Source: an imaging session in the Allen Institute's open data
# A band of change-sensitive neurons in the visual cortex of a learning mouse

Mouse primary visual cortex is usually described as a mixture, in which neighbouring neurons prefer different things. The patch described here fits that description for which picture each cell likes. It does not fit for how strongly each cell reacts when the picture changes. The neurons that react most are concentrated in a band about 160 µm wide, which crosses the whole field of view and recurs at four successive depths. For a repeated picture, the band is almost invisible. For a changed one, its cells respond half as much again as those on either side.

This is one hour in one mouse, so the band is an observation awaiting repetition. The same hour shows the order in which cells at different depths respond, a group of neurons that echoes the last picture while the screen is blank, and a cortex that keeps signalling changes after the animal has stopped reporting them.

## The circuit and the task

Visual signals from the thalamus arrive mainly in layer 4 of primary visual cortex and spread to the layers above and below. Layer 1, at the surface, holds a few inhibitory cells and receives feedback from other areas.

In this 15-week-old female mouse, neurons of all types carried a fast calcium indicator, jGCaMP8s, concentrated in their cell bodies. Most will have been excitatory. Two-photon imaging followed 2,541 of them in eight stacked planes, each 400 µm square, from 36 to 320 µm deep. Each plane was sampled 9.5 times a second, so finer timings come from averaging many flashes. Activity is given as the percentage by which a cell's fluorescence rises.

The mouse was at the first training stage that uses natural photographs. One of eight images flashed for 250 ms, every 750 ms, on a grey screen. After a run of repeats the image changed, and a lick 150 to 750 ms later earned water. Premature licks postponed the change. There were 273 changes. For 37 minutes the mouse reported 65 of 131 scored changes, while licking to 16% of comparable repeats. Then it quit, reporting only 2 of the next 125, although it still collected free water. It often fidgeted but almost never ran.

The familiar results all held. Of the cells, 87% distinguished among the images, and together they identified the image on about 99% of flashes. A changed image evoked 2.1 times the response of a well-repeated one, with 61% of cells significantly favouring changes and 1% favouring repeats. Three quarters of that extra activity was gone by the second flash. Earlier work on this task found that synapses which weaken with use can account for such adaptation, and can serve as the short-term memory the task needs (Hu and colleagues, 2021).

## Sensitivity to change forms a band

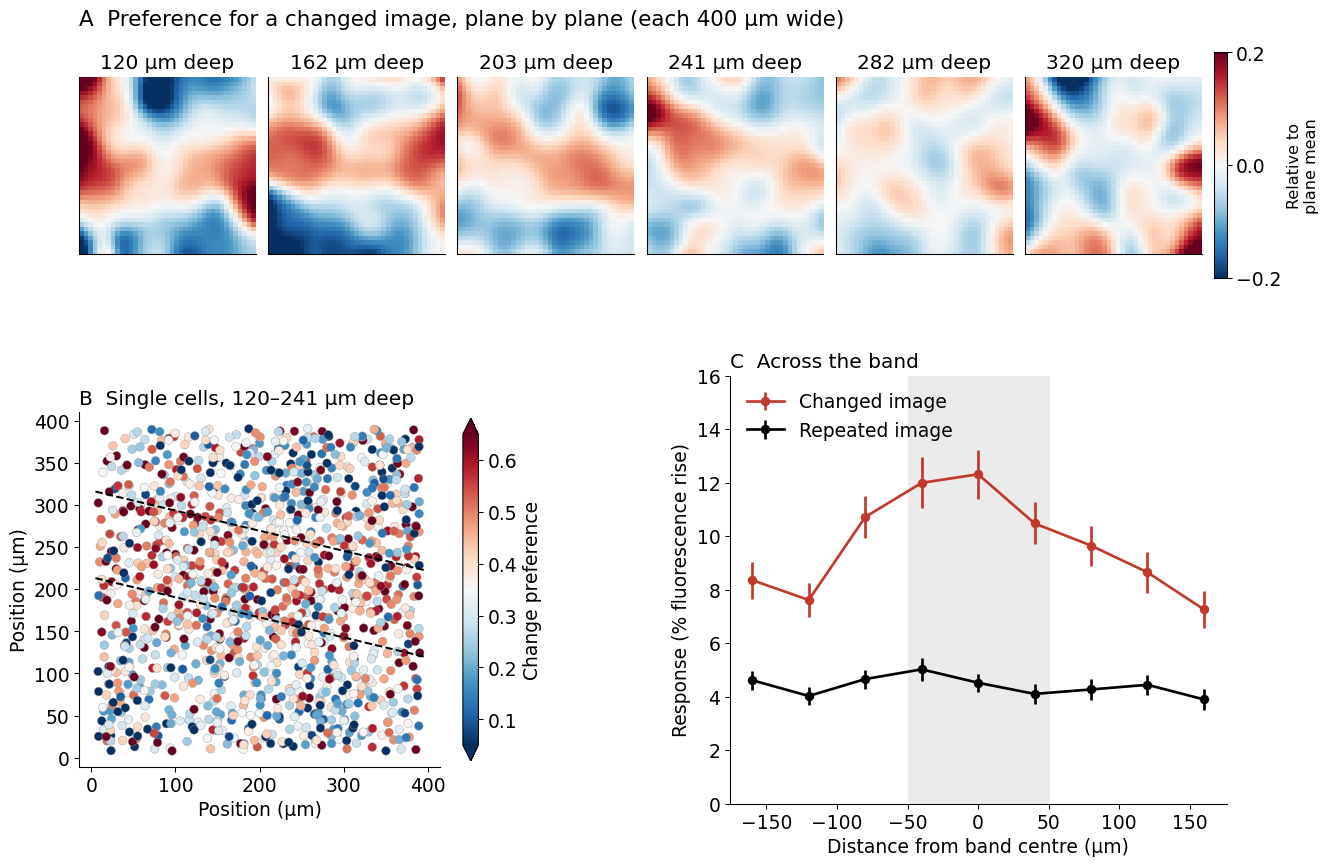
*Red marks a stronger preference for changes, defined as the difference between change and repeat responses divided by their sum. Dashed lines and shading mark the band's core. Bars are standard errors across cells.*

Between 120 and 241 µm deep, the 444 neurons within 50 µm of the band's centre line responded to a change with a 12.0% rise. The 628 neurons on the flanks, more than 110 µm away, managed 7.7%. Their responses to repeats were nearly equal, at 4.6% and 4.2%. A change therefore multiplied the response by 2.6 in the band and by 1.8 on the flanks, and the two flanks agreed with each other. Each plane showed this contrast when the band's position was taken from the other planes alone.

The band's width at half height was about 160 µm, with a plausible range of 130 to 210 µm. It was at least 400 µm long. The four planes, singled out after their maps were seen, lined up better in their true orientation than in 99% of rotated or mirrored arrangements. Yet the band is a statistical bias with soft edges. Among responsive cells, 40% in the band more than tripled their response at a change, against 14% on the flanks, and position explained only about a tenth of the variation between cells.

The ordinary explanations fall short. The band appeared for seven of the eight images, so no single picture produced it. It remained when the mouse was neither moving nor licking, with ratios of 2.3 against 1.8. It was the same whether the glow of the surrounding tissue was left in or subtracted in full. The band did lie in a somewhat brighter part of the field, between surface blood vessels, but the contrast held among the brightest third of cells (2.7 against 1.8) and the dimmest third (2.4 against 1.8). Cells stacked in neighbouring planes had largely independent activity, so these were not the same neurons seen four times.

Other work shows that mouse cortex has more spatial structure than its reputation suggests. Visual cortex contains domains favouring light or dark (Tring and colleagues, 2022). It also has modules that receive different thalamic inputs in layer 1 (Meier and colleagues, 2025, a preprint). In higher auditory cortex, upper-layer neurons that detect unexpected sounds cluster together (Mizutani and colleagues, 2026).

My guess is that the band marks a territory whose inputs are stronger when fresh and weaken more with use. A serious alternative is that it reflects the map of visual space: these cells may view a strip of the screen where the photographs share some feature, or which the mouse favours. Receptive fields were not mapped, so both readings stay open.

## Band cells amplify their own preferences

The band does not broadcast a general alarm. For a band cell's best image, a change lifted the response from 15% to 36%. For its worst image, the response rose only from 0.4% to 2%. Flank cells went from 14% to 25% for their best image. The extra activity thus says which picture has arrived, as expected if the cell's usual inputs return at full strength. It is also informative: 100 band cells told a change from a repeat on 83% of flashes, against 77% for 100 flank cells.

Image preference itself was thoroughly mixed. Neighbours 20 to 50 µm apart shared a favourite image 14% of the time, and cells more than 300 µm apart did so 13% of the time. The correlation between their responses across the eight images fell from just 0.05 to 0.025 over that distance. Such weak clustering agrees with earlier measurements using gratings (Ringach and colleagues, 2016). Shared flash-to-flash fluctuations were similarly faint, falling from 0.07 to 0.04. They were about equally weak, at 0.05, for cells stacked 120 µm or more apart in depth.

One result argues against the band being a private network. Pairs of band cells 100 to 200 µm apart did fluctuate together more than flank pairs, at 0.057 against 0.038. But nearly all of that difference came from following the whole population more closely. Band cells seem to share a property more than they share a conversation.

## Responses begin at middle depth, and change matters more towards the surface

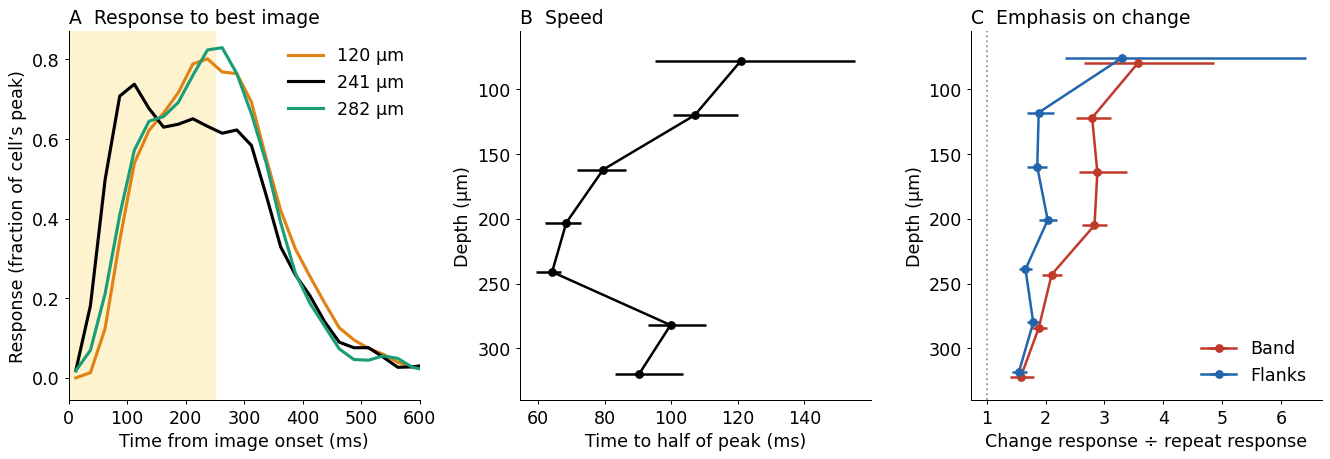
*Yellow marks the image. Panel B shows the median cell. Bars are 95% intervals across cells.*

The first sign of a new image appeared roughly 30 to 50 ms after its onset, in cells at 203 and 241 µm. Among 1,331 strongly driven neurons, the median cell at 241 µm reached half its peak response to a repeated image in 64 ms. Cells above followed in order: 68 ms at 203 µm, 80 ms at 162 µm and 107 ms at 120 µm. Below, the step was abrupt, with cells at 282 µm taking 100 ms and those at 320 µm about 90. The planes at 120 and 241 µm were scanned at the same instant, so the microscope did not create their 43 ms difference.

Responses came in two broad shapes. Some peaked near 100 ms and then sagged, while others built until the image ended. Early peaks made up 61% of responses at 241 µm, but only about 30% at 120, 282 and 320 µm. Shape belonged only partly to the cell. It agreed 90% of the time between separate showings of the same image, and 70% of the time between a cell's two best images.

This order suggests that thalamic input lands near 200 to 240 µm and that local circuits then recruit cells above and below. That is shallow for layer 4, and the layers were not confirmed anatomically. The delays also include the time calcium takes to accumulate, so they are not synaptic delays.

Emphasis on change followed a different order. The ratio of change to repeat response was 1.6 at 320 µm, 1.9 at 241 µm and about 2.3 from 120 to 203 µm. It was roughly 3 at 78 µm, and 3 to 4 in the 39 cells at 36 µm, presumably layer 1 inhibitory neurons. These top two planes owed their high, uncertain ratios to weak repeat responses. The extra activity itself peaked at 203 µm, at 7 percentage points against 5 near the surface.

Unexpectedly, most of the gradient from 120 µm downward belonged to the band. Flank cells stayed between about 1.6 and 2.0 at every one of those depths. Band cells stood at 2.8 to 2.9 in the upper three planes and dropped to 2.1 at 241 µm. At 282 and 320 µm, cells beneath the band had the same ratio as the flanks, but responded about half as much again to changes and repeats alike. No band was clear at 78 µm. The band's emphasis on change is therefore strongest just above the fastest plane. That would fit an origin in the connections leading upward from the input layer, though no connection was measured here.

## Some neurons echo the last image while the screen is blank

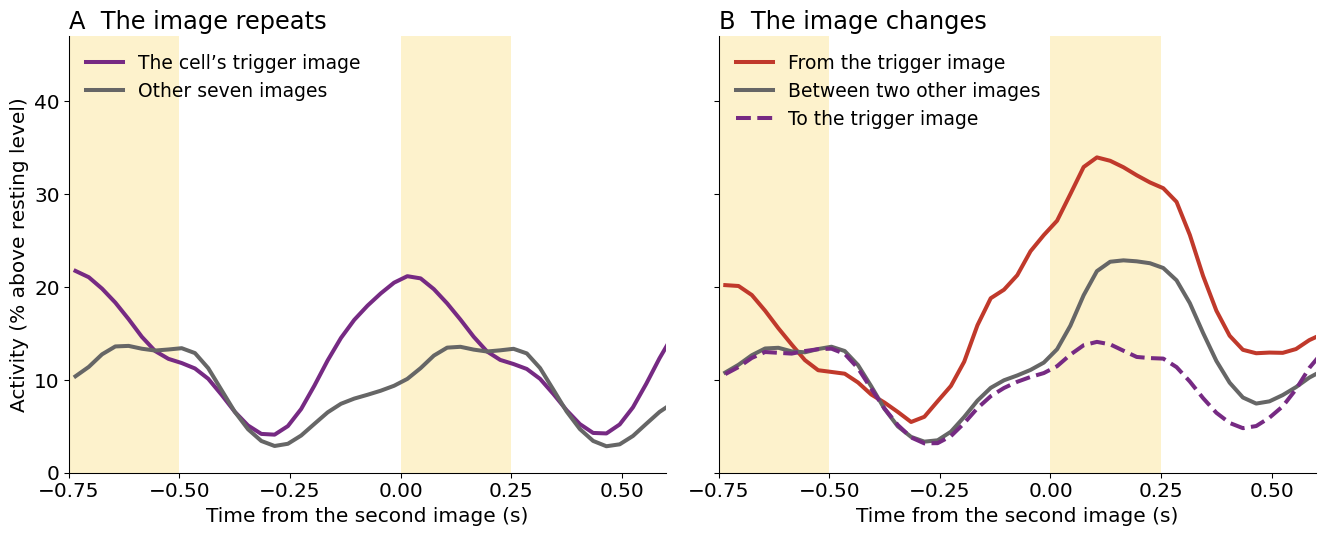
*Yellow marks the images. Average of about 400 neurons, on runs of images separate from those used to identify them.*

The cortex was not quiet between flashes. In about 400 neurons, 16% of the total, activity began to climb about 250 ms after an image vanished and rose by more than 10 points before the next flash. These cells were commoner in the two deepest planes (26%) than above (11%), the opposite of the trend for change sensitivity.

Most had a clear trigger image. Activity climbed by 13 points after that image and by 6 after the others. The extra climb needed little repetition, reaching three quarters of its full size after a single flash. It persisted when the mouse was still and after it had quit, so it was not preparation to lick. A rising signal also cannot be the fading tail of the indicator.

The trigger itself drove these cells poorly. When it returned they fell back to 14% above rest, and even when it arrived as a change they averaged only 13%. When a different image replaced the trigger they averaged 31%, against 22% for changes between two other images. That lead was mostly left over from the gap. The cells started 12 points higher after the trigger, and the new image added a similar amount in both cases, 8 points against 10. They also stood about 3 points higher just before changes than before repeats, for reasons I could not identify.

Inhibitory VIP neurons are known to ramp up between familiar images in this task, whereas ramping was rare in excitatory cells (Garrett and colleagues, 2020). The ramping cells here are too numerous for VIP neurons to be a likely full explanation. A slow rebound from image-specific suppression, or an afterimage inherited from the retina, could produce the pattern. No flash was ever omitted, so a learned expectation cannot be excluded. But a climb that follows one showing of a picture that barely drives the cell is most simply read as a rebound.

## The cortex registers changes that the mouse does not report

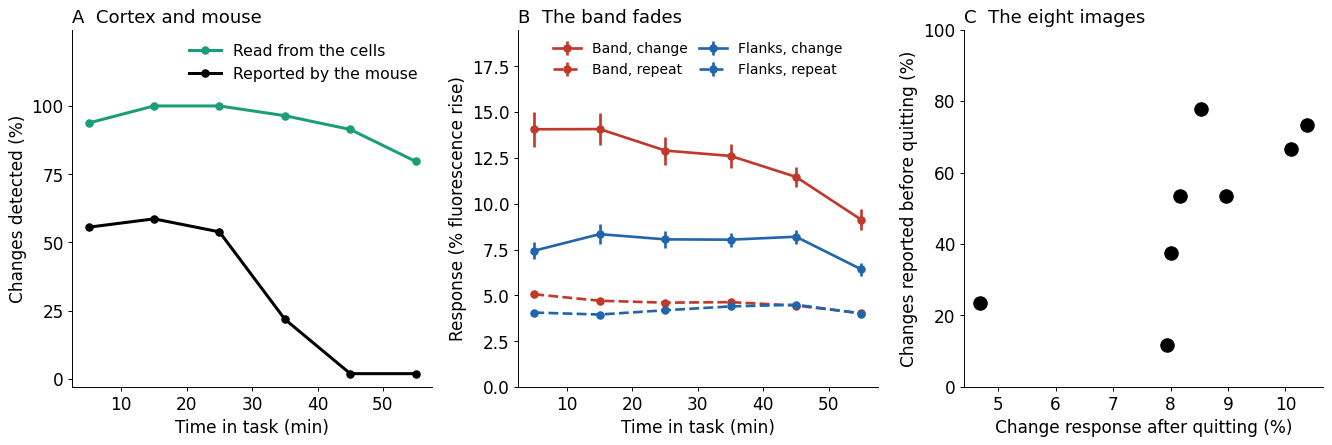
*Quitting came at about 37 minutes. Bars are standard errors across flashes. Each point in panel C is one image.*

The population's first 250 ms of activity was enough to flag 66 of the 67 changes that the mouse reported. It also flagged 65 of the 66 that the mouse missed while still working, and 108 of the 123 missed after quitting. It wrongly flagged only 5% of the preceding repeats. At this stage of learning, a small piece of visual cortex already holds enough information to do far better than the mouse.

Reported changes did evoke responses 25% larger than missed ones, but mostly because they involved different pictures. With the images and the time in the session accounted for, the difference was 8%, with a 95% margin of 13 points. The band did not reliably predict the choice either. A modest effect could be hidden, because the mouse was slow. Its median successful lick came at 630 ms, and about half of its misses while working were followed by a lick within 1.5 seconds of the change.

The pictures themselves mattered greatly. The mouse reported between 12% and 78% of changes, depending on the incoming image. Images that it reported more often tended to evoke larger change responses, even when those were measured after it had quit. With only eight images the link is tentative: the rank correlation was 0.81 (p = 0.02), or an inconclusive 0.6 with a different baseline. One possibility is that a mouse early in training reacts to the overall size of the cortical burst and has yet to exploit the finer pattern.

## The band fades over the hour

The band's change response fell from 14.1% in the first ten minutes to 9.1% in the last ten. The flanks went from 7.4% to 6.4%, having held near 8% in between. The band's advantage shrank by more than half, but it did not disappear.

It is tempting to call this a loss of attention, but the timing does not support a simple switch. The advantage was already shrinking while the mouse still worked, and showed no extra step when it quit. Reduced movement did not explain it. Runs of repeats shortened from 24 flashes to 13 as premature licks ceased, but the decline held among short runs alone. The focal planes drifted by less than 3 µm, and the band's repeat response fell by only a fifth. Gradual habituation to the eight pictures and a gradual loss of thirst or arousal both fit. In either case, the part of the change response that distinguishes the band was also the least stable part.

## Fidgeting pushes cells in opposite directions

The mouse exceeded 5 cm/s for only 0.4% of the hour, too little to measure the effects of running. It did make brief shuffles of the wheel, nine in ten of which began within a second of a lick. During them, activity rose in 46% of neurons and fell in 21%, typically by 3.4 and 2.0 points. The balance depended on depth. At 241 µm, excited cells outnumbered suppressed ones by 57% to 16%. At 120 µm the two were about equally common, at 26% and 30%.

These were stable traits. After the mouse quit, 80% of the excited cells and 90% of the suppressed cells kept their sign, and a similar pattern accompanied movements without licking. Suppressed cells had fewer bursts while their resting glow barely changed, which argues against a shift of focus.

Running is known to increase the gain of visual responses. Fidgeting here mainly added a background: activity between flashes rose from 3.6% to 5.7%, while the average response to a repeated image stayed at about 4.5%. Arousal signals acting through thalamus and local inhibition are a plausible source, although shifts of gaze could contribute.

Movement excited about the same share of cells in the band (45%) as on the flanks (43%). That gives no support for equating the band with the layer 1 modules, whose underlying cells differ in their response to locomotion, though fidgeting is a poor stand-in for running. Whether the band is a fixed feature of this cortex, a strip of the visual scene or a passing product of early learning could be tested by following the same neurons over days, with the pictures shifted on the screen.

